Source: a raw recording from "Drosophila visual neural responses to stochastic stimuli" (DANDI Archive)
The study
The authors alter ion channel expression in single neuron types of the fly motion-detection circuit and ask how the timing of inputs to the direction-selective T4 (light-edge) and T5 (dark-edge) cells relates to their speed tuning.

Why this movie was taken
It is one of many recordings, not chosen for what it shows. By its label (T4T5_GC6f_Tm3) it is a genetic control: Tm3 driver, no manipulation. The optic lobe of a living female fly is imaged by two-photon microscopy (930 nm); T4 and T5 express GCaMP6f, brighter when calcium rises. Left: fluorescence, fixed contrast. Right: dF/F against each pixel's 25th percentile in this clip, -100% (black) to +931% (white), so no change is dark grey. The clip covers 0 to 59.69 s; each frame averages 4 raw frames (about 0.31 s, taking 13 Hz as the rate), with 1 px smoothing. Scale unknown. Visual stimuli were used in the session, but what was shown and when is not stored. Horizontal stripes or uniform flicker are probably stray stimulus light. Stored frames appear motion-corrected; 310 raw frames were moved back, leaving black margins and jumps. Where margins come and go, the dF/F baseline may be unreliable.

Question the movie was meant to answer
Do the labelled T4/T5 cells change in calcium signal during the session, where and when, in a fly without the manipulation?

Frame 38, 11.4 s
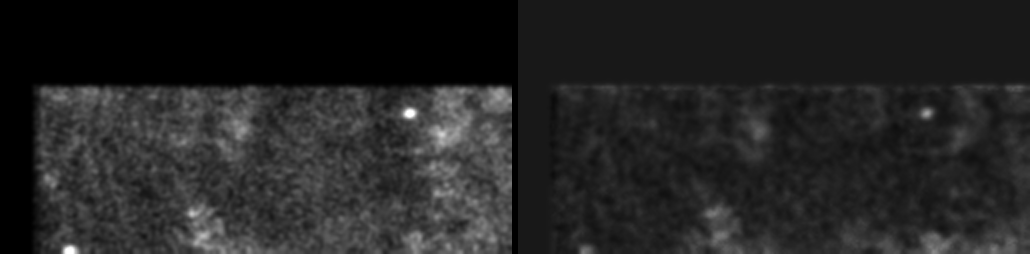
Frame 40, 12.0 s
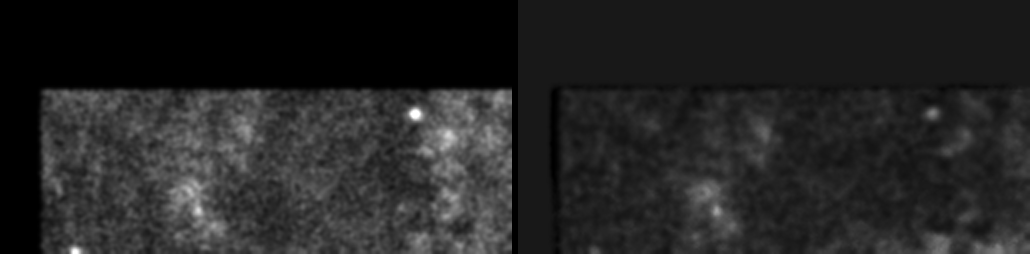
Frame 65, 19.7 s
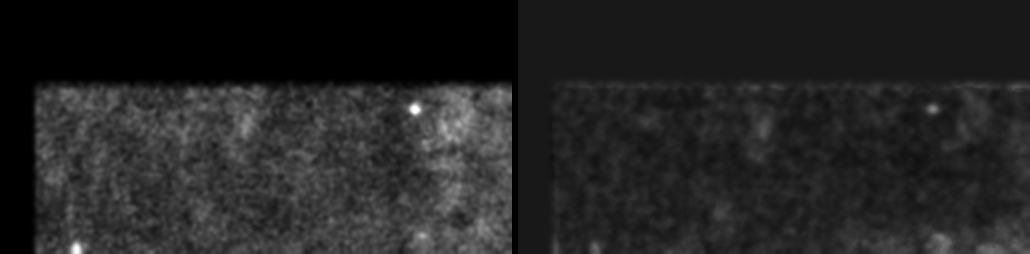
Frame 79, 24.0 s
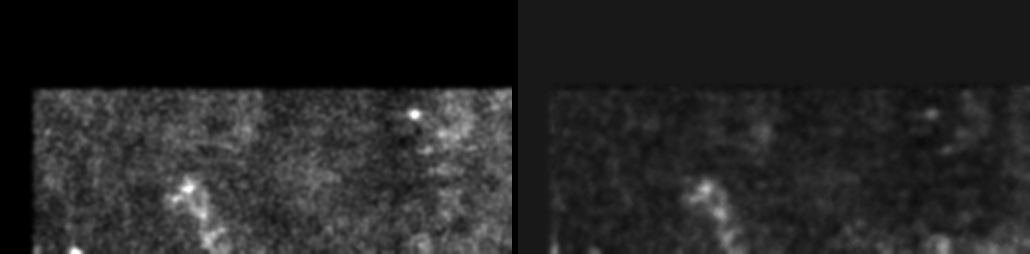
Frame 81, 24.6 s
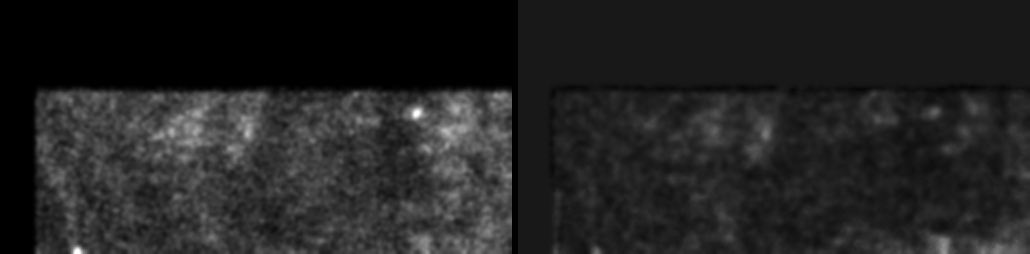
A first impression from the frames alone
The order of background-light change and neural response differs with sweep direction. Seen, using the earlier notes: for sweeps toward the patch end, the even field-wide level begins to change about 1.5 to 3 s before the arbors light (from about 9.5, 21 and 57.5 s; responses at 11.4, 23.7 and 59.1 s). For the reverse sweeps it changes at about the response (third) or after it (fourth: response from 45.5 s, level falling after about 46.5 s). Inference: stray light comes mainly from one side of the screen, and an edge crosses that side before or after these cells' receptive fields depending on its direction. That would support a reversal of stimulus direction independently of the tissue pattern, and background light could serve as a stimulus clock in recordings whose stimulus is lost.

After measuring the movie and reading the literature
Stray screen light times the fly's stimulus
A faint even glow, most likely leaking from the fly's visual display, steps up or down about every 12 seconds, and in this fly the motion-sensing cells mostly fire later along that step for sweeps one way than for the other, probably because of where on the screen they look.

What could not be tested comes first. Each file shows one sweep each way per polarity, forward always first, and the repeat forward sweep is cut off: in this fly only one of three tissue bands responds before the clip ends. No stimulus log is stored. Direction is therefore inferred.

T4 and T5 cells signal edges moving in a preferred direction. The first reader saw a field-wide glow change before the cells light in some sweeps and at or after it in others, and proposed that stray light from one side of the screen betrays direction.

The glow is real. In tissue covered in every full frame, the level goes low, high, low, high, low. The step is about equal in dim and bright pixels, most cleanly in a second fly (51.2 to 52.9 units). Calcium would scale with labelled tissue; added light would not. Clear steps at shared clock times appear in 3 of 6 movies. Frame averaging blurs timing to about 0.3 s, and the registration jumps left black margins, but neither explains steps shared with unshifted movies.

Tissue evidence for reversal is separate: in this fly activity climbs in two sweeps, descends in two, and changes column.

The order difference holds in part. Just before responses, 35 and 46% of the step is complete in forward sweeps, against 18 and 6% in reverse, and survives jittered onsets. In four other flies, onsets set by eye agree in 8 of 8 pairs, but two are within error; automatic onsets give two pairs against and one tied. The stronger wording fails: the third change starts about 1 s before the response, and the fourth is not shown to start after it.

Splitting the tissue into bands gave the most useful result. In this fly and other2 the light-on difference falls from large in the top rows to none in the bottom rows (0.60, 0.23, 0.00 and 0.46, 0.16, 0.03). That is what receptive-field position predicts: rows near the middle of the ramp are reached halfway whichever way an edge moves. The fall is not clean in the other flies. A one-sided source is therefore not needed, and time-reversing the ramp gave mixed results despite a fit that favoured it.

Leaked light as an artefact is known (PMC7515906), and edge sequences are routine (PMC13211874). The source paper could not be opened. What remains is a modest, unvalidated aid for re-using recordings whose stimulus is lost.

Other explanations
1. Margin averaging or the 30.5 s frame shift. Against: common covered area; steps recur in other2 and other3, whose captions list no large moved frames. Under 2%.

2. Widespread GCaMP signal instead of light. For: bumps at response times even in dark pixels, which contaminate the fractions; main's step is less even (41-49) than other2's. Against: plateaus of about 8-10 s, size independent of baseline. 5% as whole cause of the steps; certain as a contaminant of lead times.

3. Order difference from time in the session (adaptation, drift), since forward always came first. Sweep 5 should decide, but is cut: 10 of 15 bands for direction. 12%.

4. Polarity or calcium kinetics. Against: difference remains within polarity in main, 2 of 2. 5%.

5. One-sided light. Same sign as off-centre receptive fields; bands with no light-on difference in main and other2 argue that field position matters. 20% as an accurate description.

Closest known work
PMC7515906 (opened), nearest: states that stimulus light within the detector's range makes an artefact in the image, and filters it out. Same: leaked stimulus light. Left as new: only its use here to recover sweep time and polarity in these files.

PMC13211874 (opened): T4/T5 sessions start with light and dark edges in four directions, and background is subtracted. Differs: another dataset; no light-lag result in the passages read.

PMC8371135 (opened): aligns stimulus and imaging from saved timestamps. Differs: timing is recorded, not recovered.

PMC5047565 (abstract only): T4/T5 terminals lie in four layers for four directions; fits the column change.

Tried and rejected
- Direction from ramp shape alone: mixed.
- Dark-pixel mean as background: response bumps leaked in; low percentiles and quiet pixels used instead.
- other5: step about 4 units, fractions meaningless.
- other3 sweep 1: a 6-9 s transient spoils the 5.2 s lead.
- Sweep 5 as a repeat: cut off by the clip end.
- Raw-rate line stripes, full-session repeats, stimulus logs: not available.

